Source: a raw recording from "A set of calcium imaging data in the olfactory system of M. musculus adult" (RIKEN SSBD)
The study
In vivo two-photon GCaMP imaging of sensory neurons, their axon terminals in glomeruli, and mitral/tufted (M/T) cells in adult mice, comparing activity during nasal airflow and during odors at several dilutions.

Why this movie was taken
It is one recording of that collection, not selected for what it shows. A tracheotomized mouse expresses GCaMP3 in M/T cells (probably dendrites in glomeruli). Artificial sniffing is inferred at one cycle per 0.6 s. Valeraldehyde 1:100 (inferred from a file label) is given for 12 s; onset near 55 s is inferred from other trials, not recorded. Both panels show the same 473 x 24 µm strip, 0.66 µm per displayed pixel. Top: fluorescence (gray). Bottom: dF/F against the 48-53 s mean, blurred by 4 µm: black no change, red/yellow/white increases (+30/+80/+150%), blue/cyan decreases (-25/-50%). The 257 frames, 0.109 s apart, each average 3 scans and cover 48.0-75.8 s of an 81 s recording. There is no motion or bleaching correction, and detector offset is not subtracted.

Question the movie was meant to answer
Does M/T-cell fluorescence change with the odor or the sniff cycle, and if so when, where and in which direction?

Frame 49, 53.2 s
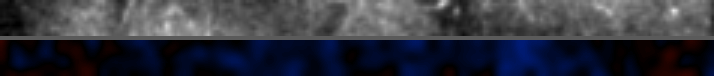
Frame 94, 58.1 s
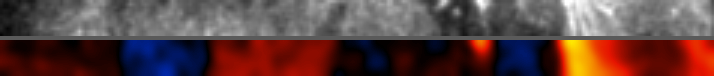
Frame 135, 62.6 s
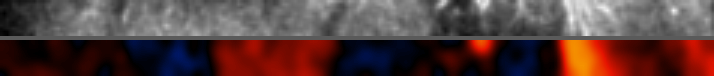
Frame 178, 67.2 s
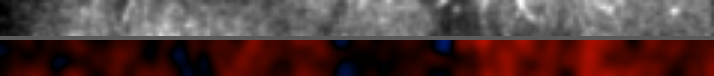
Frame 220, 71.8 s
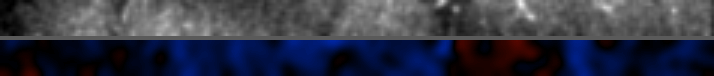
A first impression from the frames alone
The odor removes the airflow rhythm more than it lowers mean calcium. Seen: both stretches stay at a nearly constant 5-8% below baseline in frames taken at different sniff phases (55.1-66.2 s), while the neuropil beside the gap keeps alternating above and below its mean. After offset both suppressed stretches pulse again at once. Inference: the odor may cancel the phasic drive (presynaptic inhibition, shunting, or receptor antagonism by the odorant), so suppression appears as lost modulation. A mean-only map would underrate it. Because M/T calcium can sit near a floor, a small mean fall may mean nearly complete silencing.

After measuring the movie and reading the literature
Odor nearly stops sniff-locked pulsing in suppressed glomeruli
In 4 of 4 repeats in one mouse, two patches of the olfactory bulb that normally brighten with every puff of nasal air lost about two thirds of that pulsing while an odor was given, and dimmed slightly, while the tissue beside them kept about three quarters of its pulse; the dimming is roughly what losing the pulses would produce, so the odor seems to quiet these patches rather than erase only their rhythm.

What cannot be tested comes first. There is no recording of sensory terminals, no sniff trace and no true zero of fluorescence, so where the odor acts and whether these cells fall fully silent stay open. The data are one mouse, one field, one odor, four trials.

SEEN. The bulb pulses with the artificial sniff even without odor, a sharp line at 1.67 Hz. During valeraldehyde two stretches dim by 5-8% and lose most of that pulse in 8 of 8 stretch-trials, keeping on average 0.30 (S1) and 0.37 (S2) once noise is removed. The neuropil beside the dark gap keeps 0.77, and an activated neighbour's pulse about doubles. The gray fluorescence panel gives the same ratios. The loss begins within the first sniffs, lasts 12 s, and reverses at offset on a rebound of 11-12%. It stops at stretch borders. Lateral movement, averaging, blurring and color coding do not explain it. The first reader's observation stands, with two corrections: some pulse remains, and the comparison neuropil loses a quarter of its own.

NOT SUPPORTED is the headline, that the rhythm is removed more than the mean. The two percentages have different denominators, because most fluorescence is resting glow plus detector offset. In the same units the mean falls 1.4 to 4 times the amplitude lost, and a slow indicator predicts roughly 1.7 to 6.4 if a purely phasic drive disappears. The mean also drops below the former trough in 8 of 8, and fluctuations outside the sniff rhythm shrink in 8 of 8. This favors overall quieting. The margin is small in some S2 trials, non-sniff fluctuations in the neuropil fall too, and the indicator decay is assumed. I first thought one gain rule described all stretches; the neuropil's mean proved largely drift that does not recover after odor, so that claim is withdrawn. The reader's remark that a small mean fall can hide strong silencing is supported in direction only.

INFERRED, not tested. Excitatory drive carried by airflow is probably lost. In print, suppressed M/T calcium usually goes with reduced glutamate input in the same glomerulus (PMC8059884), and M/T suppression survives GABA-B block (PMC8578712). Receptor inhibition in the nose and loss of local tufted drive both remain possible.

NOVELTY. Airflow-driven activity, sniff-locking and odor suppression are known. What remains new against the nearest paper opened, PMC8059884, is the measured loss of odor-free rhythm beside the mean. The likely source, Iwata et al. 2017, could not be opened and may already show it. A clean, repeatable and modest result.

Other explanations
1. Rhythm-specific cancellation with mean largely spared (the first reader's headline), 15%. For: 63-70% of rhythm against a 5-8% mean fall. Against: different denominators (resting glow and offset inflate F); the mean-to-amplitude ratio; mean below the old trough 8 of 8; non-sniff fluctuation falls 8 of 8.
2. Antiphase inhibition or phase smearing cancelling an intact input, 10%. For: odor-driven inhibition would be sniff-locked too. Against: 2f amplitude does not rise (0.05-0.28 in S1 and S2 during odor), residual phase roughly kept.
3. Out-of-focus light from activated neighbours, under 5% as the cause. For: far-left columns rise 2-9% with odor. Against: bleed would add rhythm nearly in phase and raise the mean, hiding the effect. It may explain part of the residual.
4. Movement, focus, bleaching or display, under 3%. Stretch-specific, opposite signs in neighbours, reverses at offset. Axial movement cannot be measured in this strip.
5. Global loss of airflow: excluded; N keeps 0.77 and E1 increases in 4 of 4.
Mechanisms, none tested: receptor-level inhibition in the nose; loss of local tufted-cell drive by interglomerular inhibition; presynaptic GABA-B inhibition (disfavoured by print only, PMC8578712).

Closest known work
NEAREST OPENED: PMC8059884: suppressive M/T calcium responses are nearly always accompanied by suppression of glutamate input in the same glomerulus, read as lost excitatory drive. Same: M/T glomeruli pushed below baseline. Left as new: how much of the odor-free sniff rhythm is lost per stretch, compared with the mean, under fixed artificial sniffing.
Others, judged on the passages read:
- PMC8578712 (opened): M/T suppression persists after GABA-B block, eliminated by APV+NBQX; no rhythm measurement.
- PMC6597857 (opened): artificial inhalation; detection of suppression depends on baseline activity.
- PMC13116878 (opened): basal glomerular activity partly airflow-driven, allowing graded decreases; cites Iwata 2017 for airflow responses in OSN axons and M/T dendrites.
- PMC7335155 (opened): inhibitory responses in sensory neurons and antagonism in mixtures.
- PMC7378796 (opened): sniff-locking without odor and inhibitory odor responses.
- PMC3610170 (opened): sniff-locked M/T signals.
- PMC11908152 (opened): suppressed M/T glomeruli across concentration.
- PMC5719977 (opened): no relevant passage.
- Iwata 2017, Inagaki 2020, Economo 2016: citations only, not opened.

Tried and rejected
- One gain rule for all stretches: columns gave slopes 1.9-2.8, r 0.83-0.91, but a free intercept (0.6 to 4.3), poorer fits within groups (r down to 0.58) and drift in N (ratio 0.4-1.9 after correction) weaken it. Withdrawn as a claim.
- Rhythm gone at once while the mean falls slowly: S1 tau 0.84 s raw, but 0.45 and 0.23 s after subtracting 0.1 and 0.2 of the neighbour's trace; S2 0.32 s raw. Within indicator decay; dropped.
- Frequency doubling as a sign of cancellation: absent.
- Sniff-locked lateral movement: absent (first script failed).
- "Equal loss in all stretches": rejected.
- Complete silence: not claimable; residual above noise, offset unknown.
- Processing as cause: averaging 3 scans keeps 0.95 of a 1.67 Hz rhythm in all periods alike; the 4 um blur mixes only stretch edges; one fixed baseline cannot change a before/during ratio; colour steps of about 1.5% do not matter, since the gray panel agrees. The excerpt contains all 12 s of odor and both flanks.

